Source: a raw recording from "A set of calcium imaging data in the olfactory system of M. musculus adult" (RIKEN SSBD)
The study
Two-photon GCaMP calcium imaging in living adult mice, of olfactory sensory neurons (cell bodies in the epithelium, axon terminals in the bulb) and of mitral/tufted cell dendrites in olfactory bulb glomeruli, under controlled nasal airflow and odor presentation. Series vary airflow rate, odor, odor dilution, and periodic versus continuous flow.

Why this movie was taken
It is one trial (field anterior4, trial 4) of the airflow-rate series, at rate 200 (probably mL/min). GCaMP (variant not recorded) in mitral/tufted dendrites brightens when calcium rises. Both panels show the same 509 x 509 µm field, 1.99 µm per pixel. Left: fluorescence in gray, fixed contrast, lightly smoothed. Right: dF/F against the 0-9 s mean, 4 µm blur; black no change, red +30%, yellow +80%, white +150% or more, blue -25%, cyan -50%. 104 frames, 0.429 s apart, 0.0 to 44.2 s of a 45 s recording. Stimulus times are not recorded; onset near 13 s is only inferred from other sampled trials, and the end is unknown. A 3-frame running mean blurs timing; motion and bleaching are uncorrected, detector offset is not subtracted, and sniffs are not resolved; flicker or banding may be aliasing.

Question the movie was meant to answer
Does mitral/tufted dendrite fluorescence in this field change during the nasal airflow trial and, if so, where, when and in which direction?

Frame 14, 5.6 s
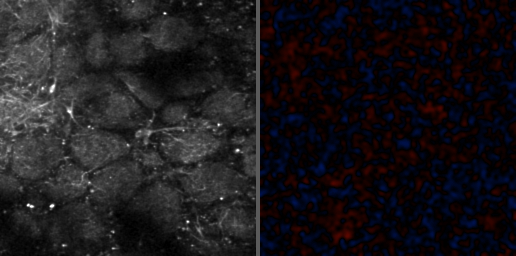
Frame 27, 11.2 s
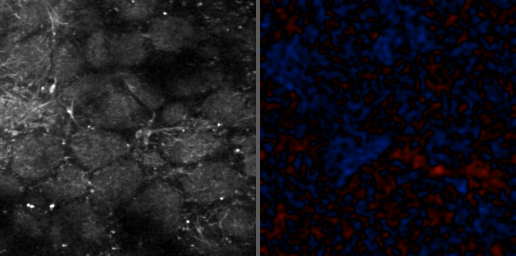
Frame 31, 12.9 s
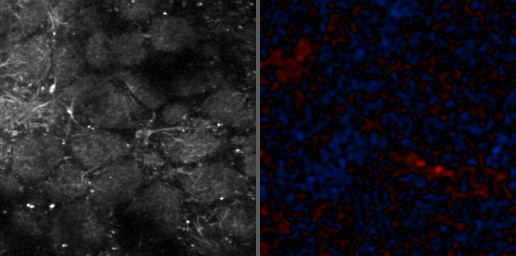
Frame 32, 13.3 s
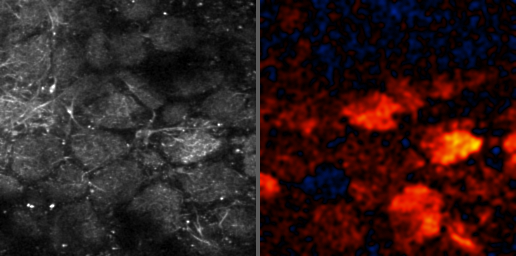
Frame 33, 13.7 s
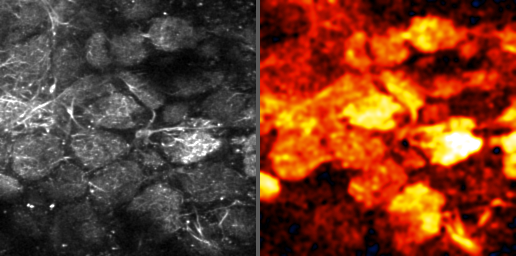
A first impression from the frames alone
Tufts that fluctuate spontaneously may be the ones airflow suppresses. Frames: at 5.6-6.0 s faint rises of a few percent lie in the larger lower-left glomerulus, the upper-left territory and the small round glomerulus above the right-hand tuft. From 9.9 to 12.9 s a weak band lies at the upper part of the territory below the right-hand tuft. The same places fall below baseline during the airflow period, and all except the upper-left rise again later. Known: most tuft calcium suppression in odor experiments accompanied reduced glutamate input (PMC8059884). Inference: glomeruli with high tonic or breathing-driven input have the most to lose, so pre-stimulus variance could predict the sign of the airflow response. The notes treated these events one by one, and the lower-right band as displacement.

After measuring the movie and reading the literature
Pre-airflow fluctuation does not clearly forecast suppression
Small calcium fluctuations before the airflow are real in mouse olfactory bulb glomeruli, but in one field filmed twice they did not reliably tell which glomeruli the airflow would dim: 5 of 7 dimmed glomeruli were above-median fluctuators, and so were 6 of 16 others.

The test that matters came out inconclusive. In one field filmed twice, 5 of 7 glomeruli dimmed by airflow had above-median pre-airflow fluctuation, against 6 of 16 others (p 0.15). In the movie originally read the counts are the same; in trial 3 they are 6 of 7 and 5 of 16 (p 0.024). Measured in absolute fluorescence rather than dF/F, there is no significant relation in either trial. Raw frames, breathing, axial position, glutamate input and other animals could not be examined.

What is seen is more modest. Before the airflow, glomeruli in this field are not silent. In trial 4 the larger lower-left glomerulus, the upper-left territory and the small round glomerulus rise by 5-8% near 5.6 s, and separate sets of pixels agree. Yet across the whole field the pattern at that moment does not resemble the later airflow pattern (rho near 0), and only one of the three rises clearly recurs in trial 3. The weak 10-12 s band is real and mostly, not wholly, overlaps tissue that later dims. All four named places dim at 18-23 s, by 6-21%, in both trials, with glomerular ranking repeating at rho 0.98. Only the larger lower-left glomerulus rises again strongly in both trials.

How much each glomerulus fluctuates partly repeats (rho 0.64). Its correlation with the airflow response is negative but weak: -0.29, p 0.18 over 23 regions. Automatic segmentation gives -0.32 to -0.47, but counts one glomerulus several times. Exceptions are plain: the most variable area is not dimmed on average, and a strongly dimmed one had a nearly flat trial 4 baseline. Suppressed glomeruli do not fluctuate together.

Could processing produce it? Independent noise and in-plane motion do not explain the fluctuations. The averaging obscures timing, and dividing by an uncorrected baseline could strengthen the link: assumed offsets change the trial 3 correlation from -0.50 to -0.30. Tissue around some glomeruli fluctuates with them, and below the right-hand tuft fine structure changes with the signal in trial 3, so focus or shared neuropil remains possible there.

The cause is untested. PMC13116878, the nearest paper opened, already describes airflow-sensitive basal activity as permitting graded decreases; PMC8059884 ties suppression to reduced glutamate for odors. What would be new is fluctuation as a predictor of airflow suppression, and this is not established. A post hoc quenching of fluctuations held in 8 of 8 dimmed regions in trial 4 but 6 of 8 in trial 3; inhibition would predict it too. The likely source paper could not be read. Interest is low until many fields and animals are tested.

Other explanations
- A real but moderate predictive link, from tonic drive that airflow removes (about 25%). For: sign, trial 3, repeatable SD ranking. Against: trial 4, absolute units, exceptions: sm2, left of the right-hand tuft, is the top fluctuator on average and is not dimmed on average (-0.2/+3.4%), and lower-left-small dims -19/-23% with near-flat trial 4 baseline (0.5% shared SD).
- Fluctuation or link produced by measurement (about 15%). dF/F divides both measures by the same baseline, and the detector offset is unknown: an assumed offset moves trial 3 rho from -0.50 to -0.30 (p 0.015 to 0.16), trial 4 from -0.13 to -0.18; partial correlation on brightness is unchanged (-0.18, -0.44). Three-frame averaging lengthens events and hides their timing. Axial focus: fine structure stays stable (mean correlation 0.89-0.97), but in trial 3 it falls as the signal departs from mean below the tuft (r -0.69) and in lower-left L2 (-0.46), and surrounding tissue follows several ROIs (inside-ring r up to 0.77). Focus or shared neuropil therefore cannot be excluded there. In-plane motion is negligible.
- Independent shot noise alone (under 5%): split-half covariance removes it, apart from display smoothing across nearby pixels.
- Co-fluctuating suppressed group: not found; within-group r 0.03 and -0.01, pair pattern does not repeat (rho 0.01).
- Lost input versus inhibition as the cause of the dips: not separable here.

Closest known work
- PMC13116878 (nearest; opened as passages): awake-mouse map of basal glomerulus-specific activity, ongoing calcium fluctuations, change with nasal airflow, and a statement that basal activity allows graded decreases in 'Inhibited-glomeruli'. Same: ongoing activity as the reserve for decreases. Differs: ratiometric basal level; no test of fluctuation against airflow-response sign in passages read. Left as new: only that test, which is unresolved here.
- PMC8059884 (opened as passages): M/T calcium suppression nearly always accompanied by glutamate suppression; spontaneous transients mostly matched. Differs: odor, not airflow; no variance predictor in passages read.
- PMC11908152 (opened as passages): awake M/T glomeruli; suppression grows with excitation elsewhere, modelled with inhibition. Differs: odors; no baseline-variance predictor in passages read.
- PMC3027679 (abstract opening only, not opened): nasal flow rate reshapes rat bulb odor responses; different question.

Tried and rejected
- Baseline variance v early peak: no relation in hand ROIs (combined -0.24, p 0.27); negative in one automatic setting (61 regions, trial 3, -0.30, p 0.018).
- Baseline variance v later rise: n.s. (0.11 to 0.32).
- Largest baseline excursion v airflow: -0.20 (p 0.35), -0.40 (p 0.06), a check.
- Pairwise co-fluctuation: null.
- Dropping the five most variable regions: -0.20, -0.19 (n.s.), but -0.40 (p 0.002) at 61 regions.
- 10-px tiles -0.21 and -0.37, beyond all toroidal shifts; discounted because shifts break glomerular borders.
- Post-airflow variance v airflow: -0.39 to -0.70; discounted because it contains recovery and rebound.
- Consecutive duplicate frames or copied movies: none.
- Not possible: raw unaveraged data, detector offset, axial position, breathing, glutamate, other fields or animals.

